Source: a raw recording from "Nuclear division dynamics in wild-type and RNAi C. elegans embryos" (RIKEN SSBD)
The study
The collection consists of 3D time-lapse DIC recordings of early C. elegans embryos, either wild type or with one gene silenced by RNAi, made to measure nuclear division dynamics.

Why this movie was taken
It is one of the wild-type (N2) recordings, with no gene silenced. It was not selected for any particular event and may be uneventful. Imaging is label-free DIC: there is no fluorescent marker, and grey levels reflect optical relief, not the amount of any molecule. The six panels (three across, two down) are six focal planes of the same embryo at the same time, 3.5 µm apart, in reading order, so a nucleus can pass from one panel to the next and one nucleus may show in neighbouring panels. There is no projection. Scale 0.158 µm per pixel, so each panel is about 63 µm wide if this applies to the file's 1200 by 800 pixels. 180 frames, 40 s apart, 0 to 119.3 min; time since fertilisation is not recorded and anterior is not marked. Each frame was shrunk and divided by its median brightness, so overall brightness changes cannot be interpreted. 27 frames are missing and appear black; these are not biological events.

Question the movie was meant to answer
When and where do nuclei divide in an unperturbed early embryo, and how are the divisions timed relative to one another?

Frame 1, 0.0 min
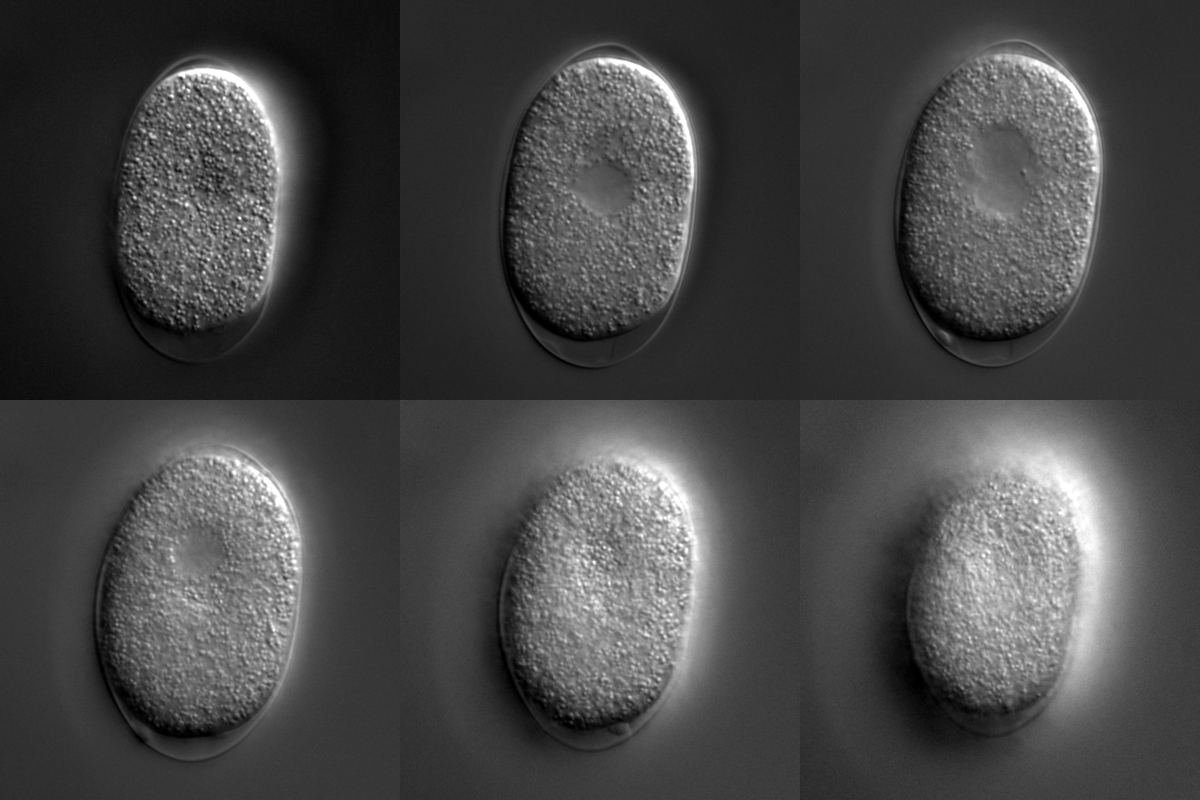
The system is a wild-type C. elegans zygote: one large cell packed with yolk granules inside a rigid eggshell. Nuclei and spindles exclude these granules, so DIC shows them as smooth areas without any label. After fertilisation, known work shows that the oocyte pronucleus migrates to the sperm pronucleus near the posterior. Dynein and microtubules from the sperm-derived centrosomes then centre and rotate the pair. PAR polarity displaces the first spindle posteriorly, giving a larger AB and a smaller P1, and AB then divides before P1. The recording provides an unperturbed baseline for where nuclei divide and how far apart in time the lineages fall.

The embryo is still one cell, with no furrow or internal membrane, and has not visibly entered mitosis. Its smooth nuclear area spans about three focal planes, sits off-centre toward one pole, and shifts and lengthens between planes. This fits two apposed pronuclei stacked obliquely, probably just after meeting, though one large nucleus is not fully excluded. The cell has withdrawn from the shell at the opposite pole, where a small body lies in the gap. If that is a polar body, this pole is probably anterior, and the pronuclei lie in the posterior half, awaiting centration.

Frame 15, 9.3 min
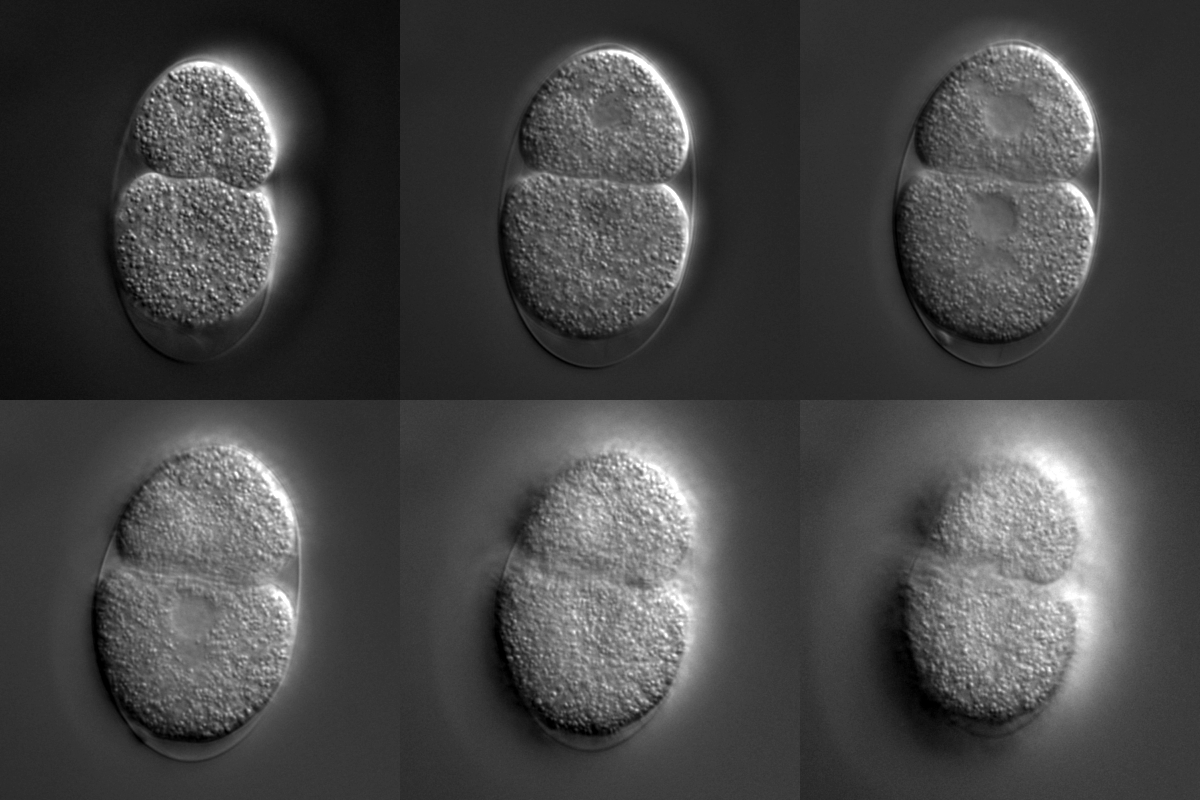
The zygote has completed its first, unequal division. By 0.7–1.3 min the nuclear area has moved to the cell centre and is clearly two-lobed, with an indentation between the lobes. This fits dynein-driven centration of two apposed pronuclei. By 2.7 min the sharp round area has shrunk to a blurred patch, so the nuclear envelopes have probably opened between 1.3 and 2.7 min. By 4.0 min a narrow clear zone lies along the long axis, as expected for a spindle.

A furrow is already notching the cell by 5.3 min, and at 6.0 min smooth areas lie toward both poles, as in late anaphase or telophase. The furrow closes unevenly: at 6.0 min a membrane already crosses the deeper planes while the others are only notched, consistent with the lopsided actomyosin ring known in this zygote. By 8.0 min the cells are separate, with nuclei reforming.

The larger cell, AB, lies next to the presumed polar body, which strengthens the anterior assignment; the smaller is P1. At 9.3 min both are in interphase. The clear patch beside AB's nucleus, away from the new boundary, is probably its centrosome region.

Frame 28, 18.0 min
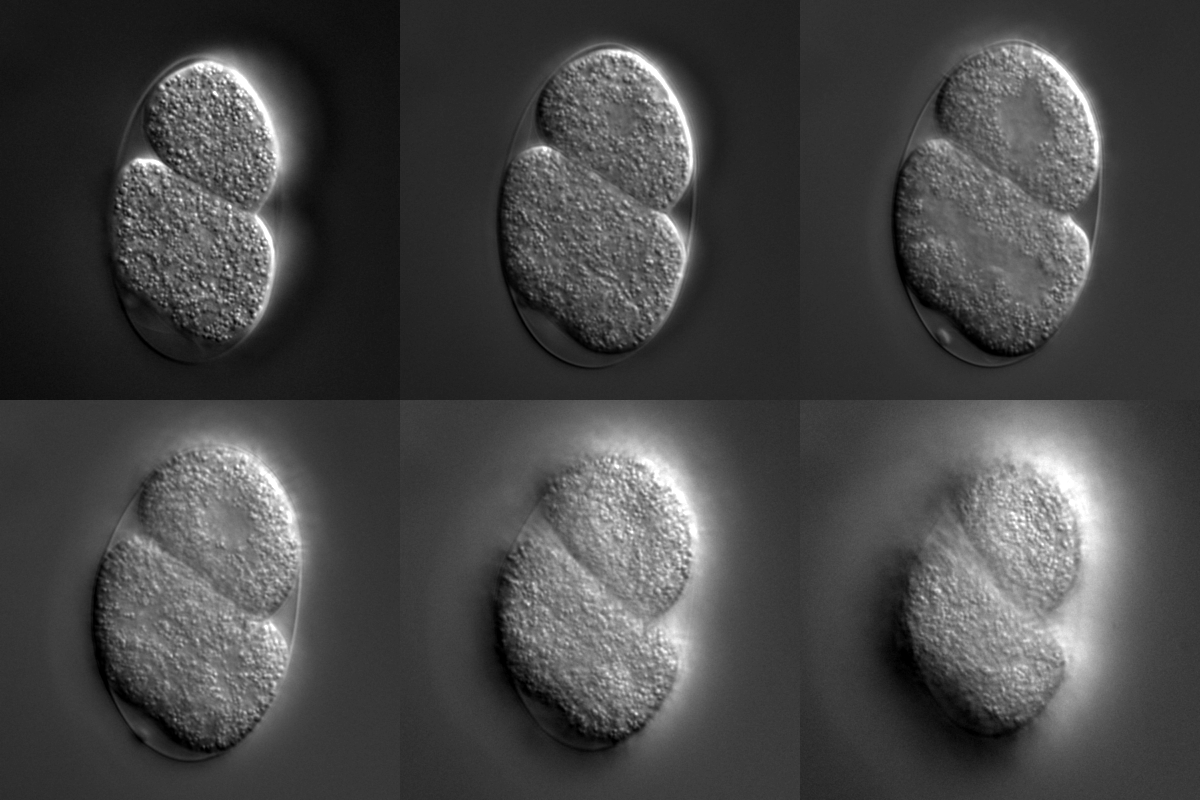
AB has entered anaphase while P1 lags. Through interphase both nuclei swell, and AB's moves from the new boundary to the cell centre. From 13.3 to 16.7 min AB shows granule-free centres with radiating texture in planes above and below its nuclear area, so its centrosomes probably sat along the viewing axis.

By 18.0 min AB is stretched obliquely within the focal plane, with smooth areas near both ends and an indentation beside the polar body, probably the early furrow. The spindle has therefore apparently swung into view within about 80 s. In other embryos AB skews by about 37° in the anterior–posterior/dorsal–ventral plane as it divides, and the skew rate follows chiral counter-rotating cortical flows rather than the rate of spindle elongation [PMC7394549]. Such flows, the shell limiting elongation in the shallow direction, or rolling of the whole embryo could each contribute here; none is resolved. The AB–P1 boundary has tilted too, and one AB end now reaches past P1's flank. In known embryos that end becomes ABp, marking the dorsal side.

P1's clear area is angular but undivided, suggesting entry into mitosis. The lag fits PAR-dependent enrichment of PLK-1 and CDC-25 in AB, with checkpoint delay in P1.

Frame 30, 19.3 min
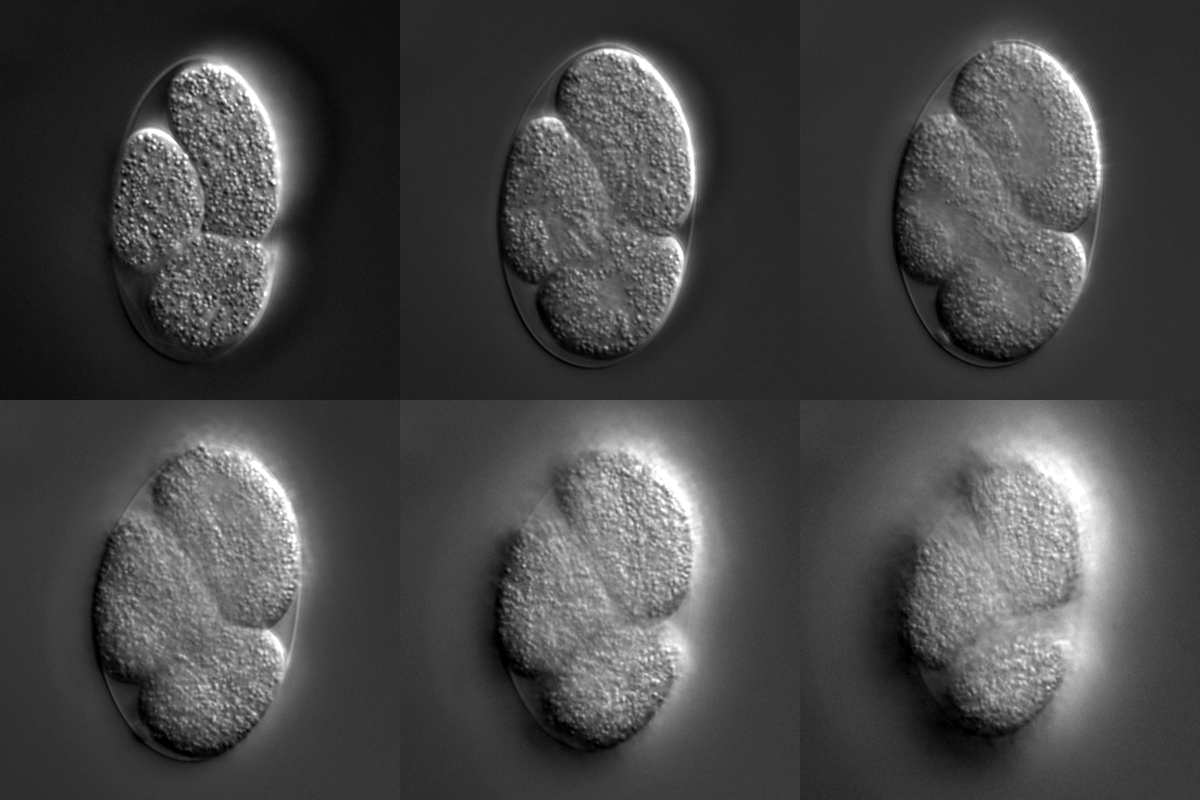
AB is in cytokinesis, cutting itself into an anterior ABa and a more posterior ABp, while P1 has still not divided. A boundary separates the daughters in both the shallowest and the deepest planes, but in the middle planes they remain joined by cytoplasm lying against P1, with a deep notch beside the polar body. The ring has thus closed around a mid-depth bridge, with the furrow cutting in mainly from AB's free surface rather than from its contact with P1. This confirms the indentation at 18.0 min as the early furrow. Smooth areas within each daughter fit separated spindle poles and chromosomes in telophase, though no round nucleus is yet clear.

ABp has slid about 5 µm further along P1's flank, and P1 has become longer and narrower beside it. AB's elongation inside the shell probably drives both changes, turning a two-cell row toward the rhomboid four-cell arrangement. ABp's side is thus probably dorsal. P1's clear zone now runs roughly along its long axis without visible separation, so it is probably in mitosis before anaphase, preserving the AB-first order.

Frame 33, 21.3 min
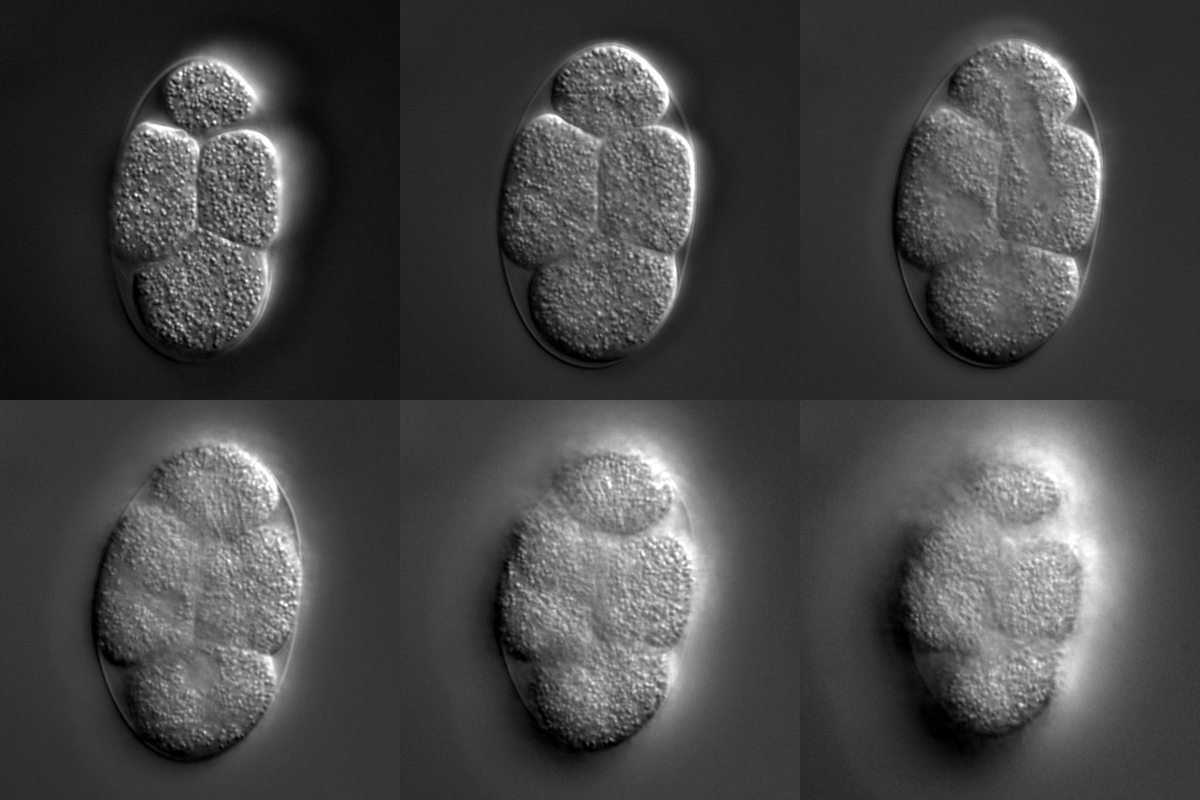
P1 has entered cytokinesis, bringing the embryo to its four-cell arrangement while AB's division finishes. The narrow bridge still joining ABa and ABp at 20.0 min is closed off by 21.3 min in most planes, although neither daughter yet shows a clearly round nucleus.

P1's granule-free zone lengthens along the embryo's long axis as its spindle elongates. Its furrow is evident by 20.7 min, roughly 2.7 min after AB's first indentation, so the AB-first order holds. By 21.3 min P2 is cut off from EMS in the shallowest and deepest planes, but a smooth column still crosses the division plane mid-depth, probably the late spindle and midzone. P2 looks smaller, fitting another PAR-dependent asymmetric division.

ABp and EMS now lie side by side along a straight boundary, supporting ABp's side as dorsal and EMS's as ventral. P2 abuts EMS and apparently ABp, but not ABa. In known embryos, those contacts let P2 signal through Notch to ABp and Wnt to EMS; signalling itself is not visible here.

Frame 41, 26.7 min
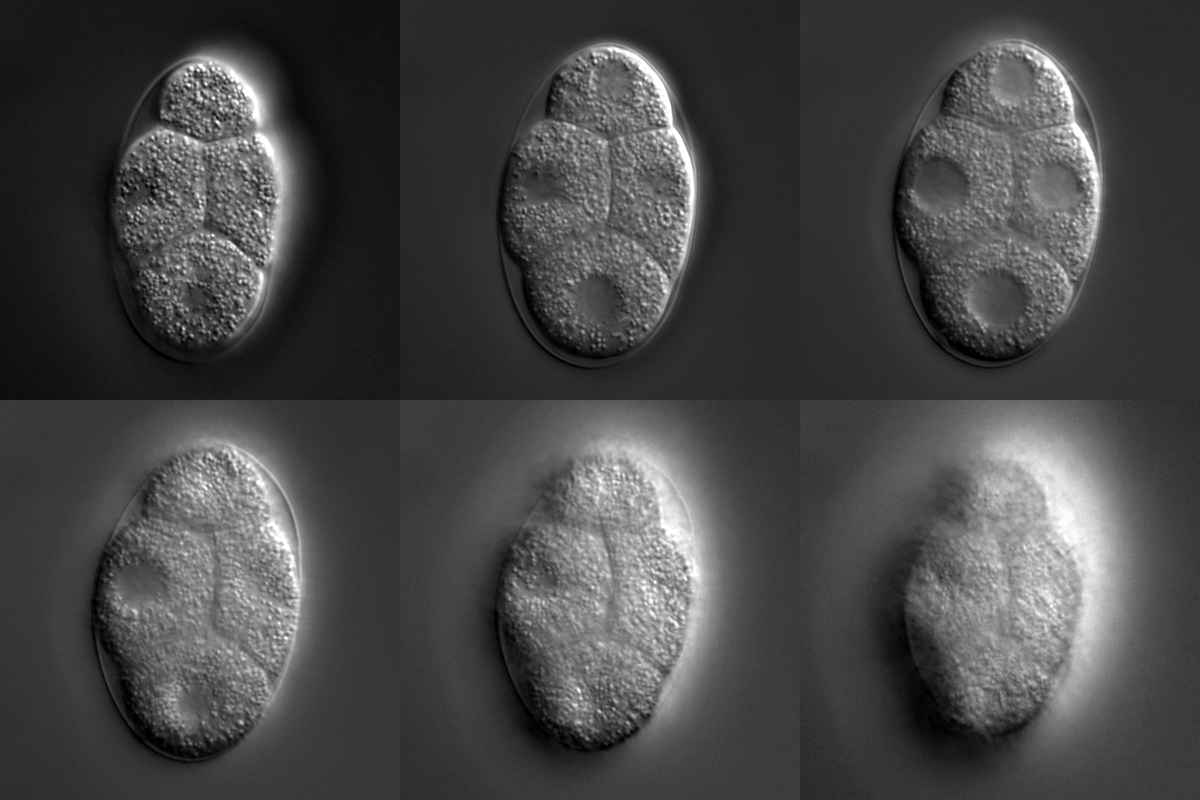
All four cells have left mitosis and are in interphase, rebuilding and enlarging their nuclei. P2 and EMS are fully separated by 22.0 min, when the late spindle column between them is gone. By 23.3–24.0 min the nuclei of ABa and of P2 are both sharply round, while EMS's is still diffuse. P2, born after the AB daughters, has therefore rebuilt its nucleus at least as fast as they have, so nuclear clarity does not simply follow division order. By 26.7 min every cell has a round, granule-free nucleus, ABa's largest and P2's smallest. This growth probably reflects nuclear import and chromatin decondensation. The ABa and ABp nuclei also reach shallower planes, through swelling, movement or both.

ABp's nucleus sits toward the presumed dorsal shell and EMS's toward the ventral shell, away from their shared boundary.

The cells also relax from rounded division shapes and press together: P2 now lies broadly across both ABp and EMS, confirming its contact with ABp, and ABa bulges against both. Falling cortical tension after cytokinesis and cadherin adhesion probably widen these contacts. No cell shows a new spindle or furrow yet.

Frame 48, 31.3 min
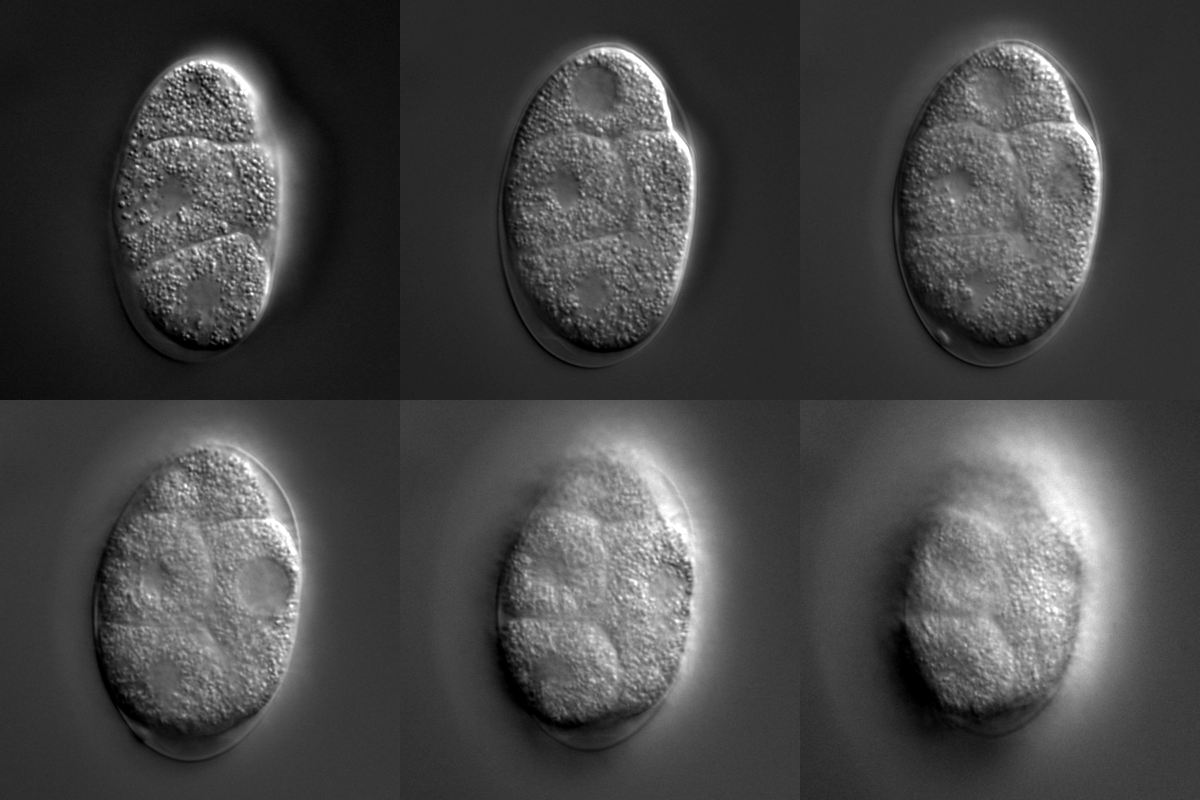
ABa and ABp have entered mitosis together while EMS and P2 remain in interphase. Both AB daughters keep round nuclei through 28.0 min; by 30.0 min ABa's is reduced and angular and ABp's is shrinking, and by 30.7 min small granule-free patches recur through several planes of each cell. This suggests nuclear envelope breakdown, with spindles lying largely along the viewing axis, probably the future left–right axis, as known for AB daughters.

By 31.3 min, ABp spreads across EMS in the shallowest plane, while ABp and ABa stand out as rounded cells in the deepest. EMS's round nucleus drops about one plane within 40 s as P2's becomes clearer in a shallower one. Elongating AB spindles, probably in anaphase, may be pushing against the shell and displacing EMS, or rolling the embryo. Chiral spindle skew is known at this stage, but not separable from rolling here. No furrow is clear, though one facing the viewer would be hard to see.

ABa also withdraws from the anterior shell, exposing a small body, probably a polar body.

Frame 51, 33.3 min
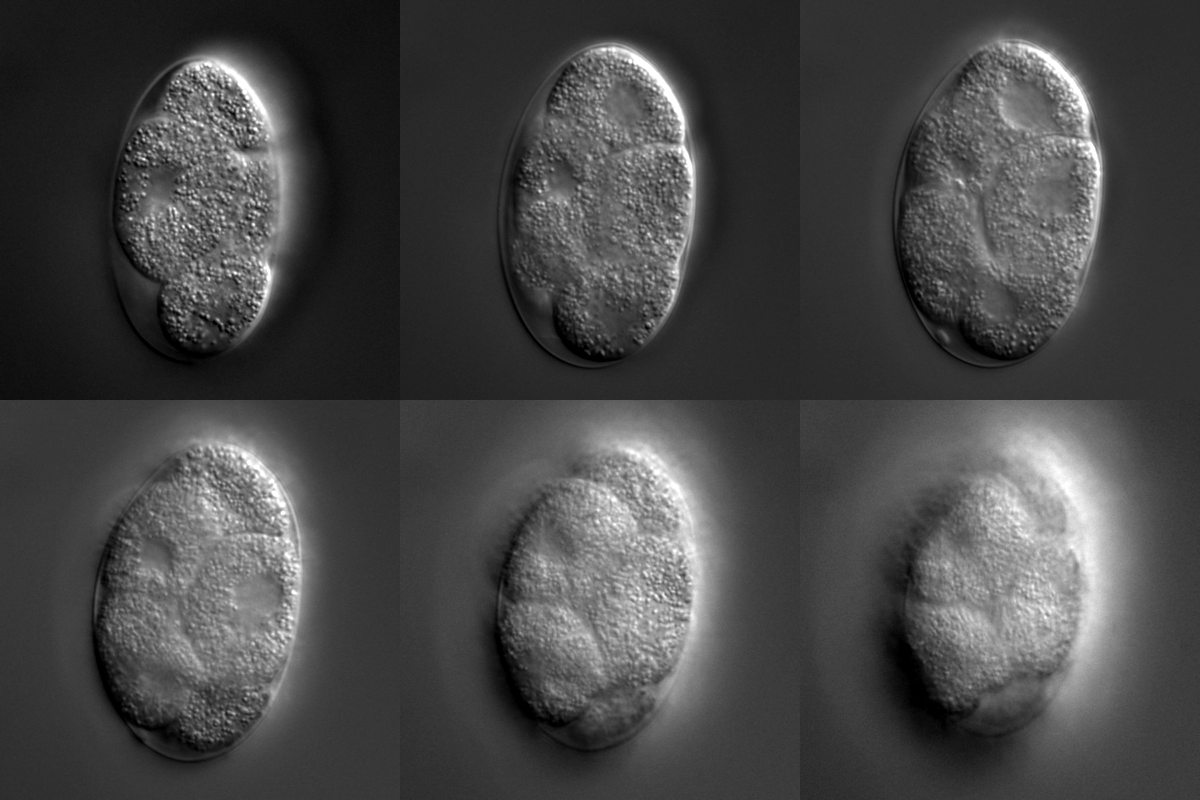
ABa and ABp have now pulled into shallow and deep daughters and are probably in late cytokinesis, while P2 and EMS keep nuclei. ABa's shallow part pushes toward the anterior pole and away from the dorsal shell by 32.7 min, whereas its deep part retreats from that pole, leaving a gap; ABp's deep part also shifts posteriorly. A sharp new boundary at mid-depth is probably where furrowing cells and EMS meet, though complete separation is not clear.

These opposite shifts at different depths, with EMS's nucleus still in its former plane, favour true spindle and cell skew over whole-embryo rolling. Known work attributes this skew to chiral actomyosin cortical flows, which place left AB daughters anterior to right ones. If the first panel is nearest the viewer, the shallow daughters are left (ABal, ABpl) and the direction matches.

P2's enlarged nucleus sinks about one plane and shifts ventrally, probably pushed by the advancing ABp daughters. EMS's nuclear outline is softening, possibly approaching mitosis.

